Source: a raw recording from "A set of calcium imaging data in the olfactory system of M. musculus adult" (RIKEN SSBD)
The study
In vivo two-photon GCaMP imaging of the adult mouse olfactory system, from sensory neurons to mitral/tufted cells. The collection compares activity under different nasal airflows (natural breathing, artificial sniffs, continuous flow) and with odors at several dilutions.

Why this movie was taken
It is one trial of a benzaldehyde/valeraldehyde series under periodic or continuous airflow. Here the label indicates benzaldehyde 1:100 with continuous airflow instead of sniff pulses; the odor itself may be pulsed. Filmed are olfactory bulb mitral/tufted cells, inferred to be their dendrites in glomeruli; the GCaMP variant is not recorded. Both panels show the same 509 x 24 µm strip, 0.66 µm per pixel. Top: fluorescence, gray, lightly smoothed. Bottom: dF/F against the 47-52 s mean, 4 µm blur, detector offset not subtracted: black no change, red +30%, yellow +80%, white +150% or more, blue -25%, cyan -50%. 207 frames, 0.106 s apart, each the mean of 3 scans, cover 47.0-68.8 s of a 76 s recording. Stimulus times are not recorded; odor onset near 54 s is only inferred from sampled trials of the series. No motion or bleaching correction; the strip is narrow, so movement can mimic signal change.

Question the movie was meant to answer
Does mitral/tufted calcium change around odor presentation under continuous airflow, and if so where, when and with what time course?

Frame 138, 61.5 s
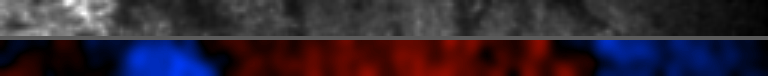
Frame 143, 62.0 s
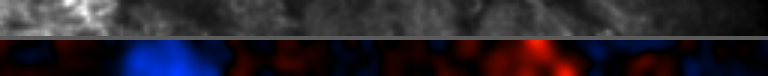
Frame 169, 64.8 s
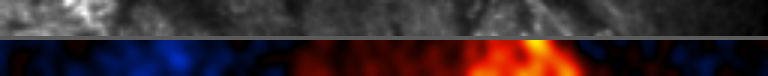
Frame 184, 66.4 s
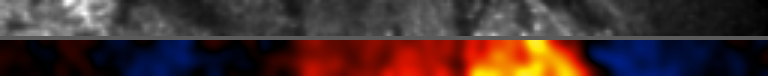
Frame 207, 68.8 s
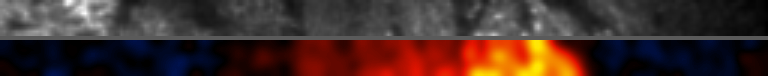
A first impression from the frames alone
A late, non-rhythmic response grows after the collapse and recruits glomeruli in the original order. Seen: after nearly returning to baseline at 61.5-62.0 s, the pair climbs through 62.6-64.8 s and is still high at 68.8 s. The middle glomeruli gain only faintly by 64.8 s and clearly by 66.4 s. The pair-then-middle order matches onset, but over seconds rather than tenths of a second. Known: odor-evoked activity can outlast a stimulus in the bulb. Inference: simple odor washout should give a decaying response that loses less sensitive glomeruli. A rising response that adds glomeruli instead suggests a renewed low-level odor supply, slow recovery from adaptation or inhibition, or recurrent excitation in the bulb. The notes report a similar late plateau in the repeat trial.

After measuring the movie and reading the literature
Activity slowly returns after odor pulses end
After the pulsed response in a mouse's smell center collapses, the two most strongly driven units brighten again over several seconds in all four steady-airflow trials, and neighboring units rise above baseline about a second later in the two benzaldehyde trials only; the cause is untested.

The deciding tests could not be run. There is no blank trial, no odor or airflow trace, no receptor-axon recording, and the file stops at 68.8 s. What follows is a confirmed observation with an inferred cause, in one strip and apparently one animal.

Seen: mitral/tufted dendrites follow a pulsed drive at 1.65 Hz from 55 to 61 s. When it ends, the two strongest glomeruli fall from over +200% to +9 and +17%, then climb to +95 and +110%. A late rise of this pair above baseline occurs in 4 of 4 continuous-airflow trials. The middle glomeruli rise above baseline in 2 of 4, both benzaldehyde, starting 0.75 to 1.7 s after the pair depending on trial and threshold. In the two valeraldehyde trials they only recover toward baseline, and start slightly before the pair.

The first reader's claim about original order is only partly right. The left patch, G2 and G3 all responded before the middle group at onset, by one frame, yet do not return late. A thin process leads the rest of its glomerulus in 2 of 2 benzaldehyde trials and 0 of 2 valeraldehyde trials. In the main trial part of that lead is slower decay.

Field-wide movement and bleaching are excluded in the main trial. Averaging three scans and light smoothing cannot create a change over seconds. Spillover is unlikely, since the flank beside the pair does not brighten.

Cause, untested: lingering odor unmasked by recovery from suppression leads at 45%. With periodic sniffs and valeraldehyde, the pair keeps sniff-locked swings about twice baseline, fading over 11 s, while the middle group's swings do not grow. Against this, washout predicts a fall, which is what that periodic trial shows; the rise under steady flow needs a second process.

A further measurement went against my first reading. Airflow pulses alone hold the middle group at about twice its steady-flow baseline, close to its valeraldehyde pulse level. Its late rise may therefore reflect airflow drive released from suppression, a rival at 17%. The pair does not share this airflow dependence of baseline. Activity generated within the bulb stands at 25%.

Nearest known work is PMC13066794, which reports long-lasting, odor-specific but inverted post-odor activity in mouse M/T glomeruli. A same-sign staggered rise is what remains new, if it is not residual odor. The source paper could not be opened and may plot this period.

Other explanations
1. Activity generated within the bulb (afterimage, rebound, recurrent excitation), about 25%. For: odor-specific post-odor activity is reported in mouse M/T glomeruli (PMC13066794); one process leads its glomerulus in 2 of 2 benzaldehyde trials. Against: that published OFF pattern is inverted relative to ON, while the pair here has the same sign.

2. Return or rebound of drive from airflow itself, about 17%. For: the mid group depends strongly on airflow, falling to 96/119 units when the rhythm stops near 73 s in trial 31; benzaldehyde-period mid levels (221/350) are below its airflow-only level, so release from suppression is possible. Against: the pair, which rises most, has the same baseline under periodic (163/159) and continuous flow (148-158/135-155 in trials 26, 29 and 30); the mid rise depends on the odor.

3. Renewed odor supply or valve leak, about 10%. For: no decay to 68.8 s after benzaldehyde. Against: no step. Untestable here.

4. Motion, bleaching, display or spillover, about 3%. Against: left patch flat, stable texture outside the pair, and the flank next to the pair does not brighten while MidA farther away does. For: pair texture drops to 0.71 and no structural channel or z-stack exists, so a purely local axial change is not strictly excluded.

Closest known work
Nearest: PMC13066794 (opened in passages). Two-photon imaging of M/T dendrites in mouse glomeruli; odor-specific activity through a 50-55 s interval after repeated presentations and 10-15 s after single ones. Same: slow odor-specific post-odor M/T activity. Differs: awake mice, OFF pattern inverted relative to ON. Left as new, if real: a same-sign rise over about 7 s in the strongest glomeruli, with an odor-dependent second group.

PMC3578271 (opened in passages): 2% of responding glomerular regions and 3% of juxtaglomerular cells have OFF responses. Differs: described as transient and scored separately from ON responses.

PMC3610170 (opened in passages): apparent offset responses in awake M/T cells can come from sniff bursts. Differs: airflow here is described as controlled.

PMC4219419 (opened in passages): new mitral cells recruited late during long odor. Differs: during, not after, odor.

PMC3027679 (opened in passages): rat M/T cells under simulated airflow, 5 s post-stimulus; no late rise in the passage returned.

Patterson et al. 2013 'odor afterimage' (title seen): not opened, a lead only.

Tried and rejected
- Field-wide motion, bleaching, gain drift, repeated frames: excluded for trial 26. Local axial change in the pair: unlikely, not strictly excluded.
- Spillover from the pair into mid: the gap between them rises with mid (98 to 125 units), but the flank on the other side does not and distant MidA does.
- Fixed lag by correlation: broad peak, r 0.86-0.91 in 26 and 0.86-0.93 in 25 over 0-1.6 s, so not decisive.
- My earlier argument that mid responds more to valeraldehyde odor, so odor identity rather than activity sets late recruitment: weakened, because airflow pulses alone drive mid.
- Processing: the movie averages 3 scans (0.106 s), smooths lightly and leaves the detector offset in. These blur one-frame onset order and shrink dF/F in dim regions, but cannot create a rise over 7 s or a lag near 1 s. The excerpt ends at 68.8 of 76 s, so peak and decay are unseen.

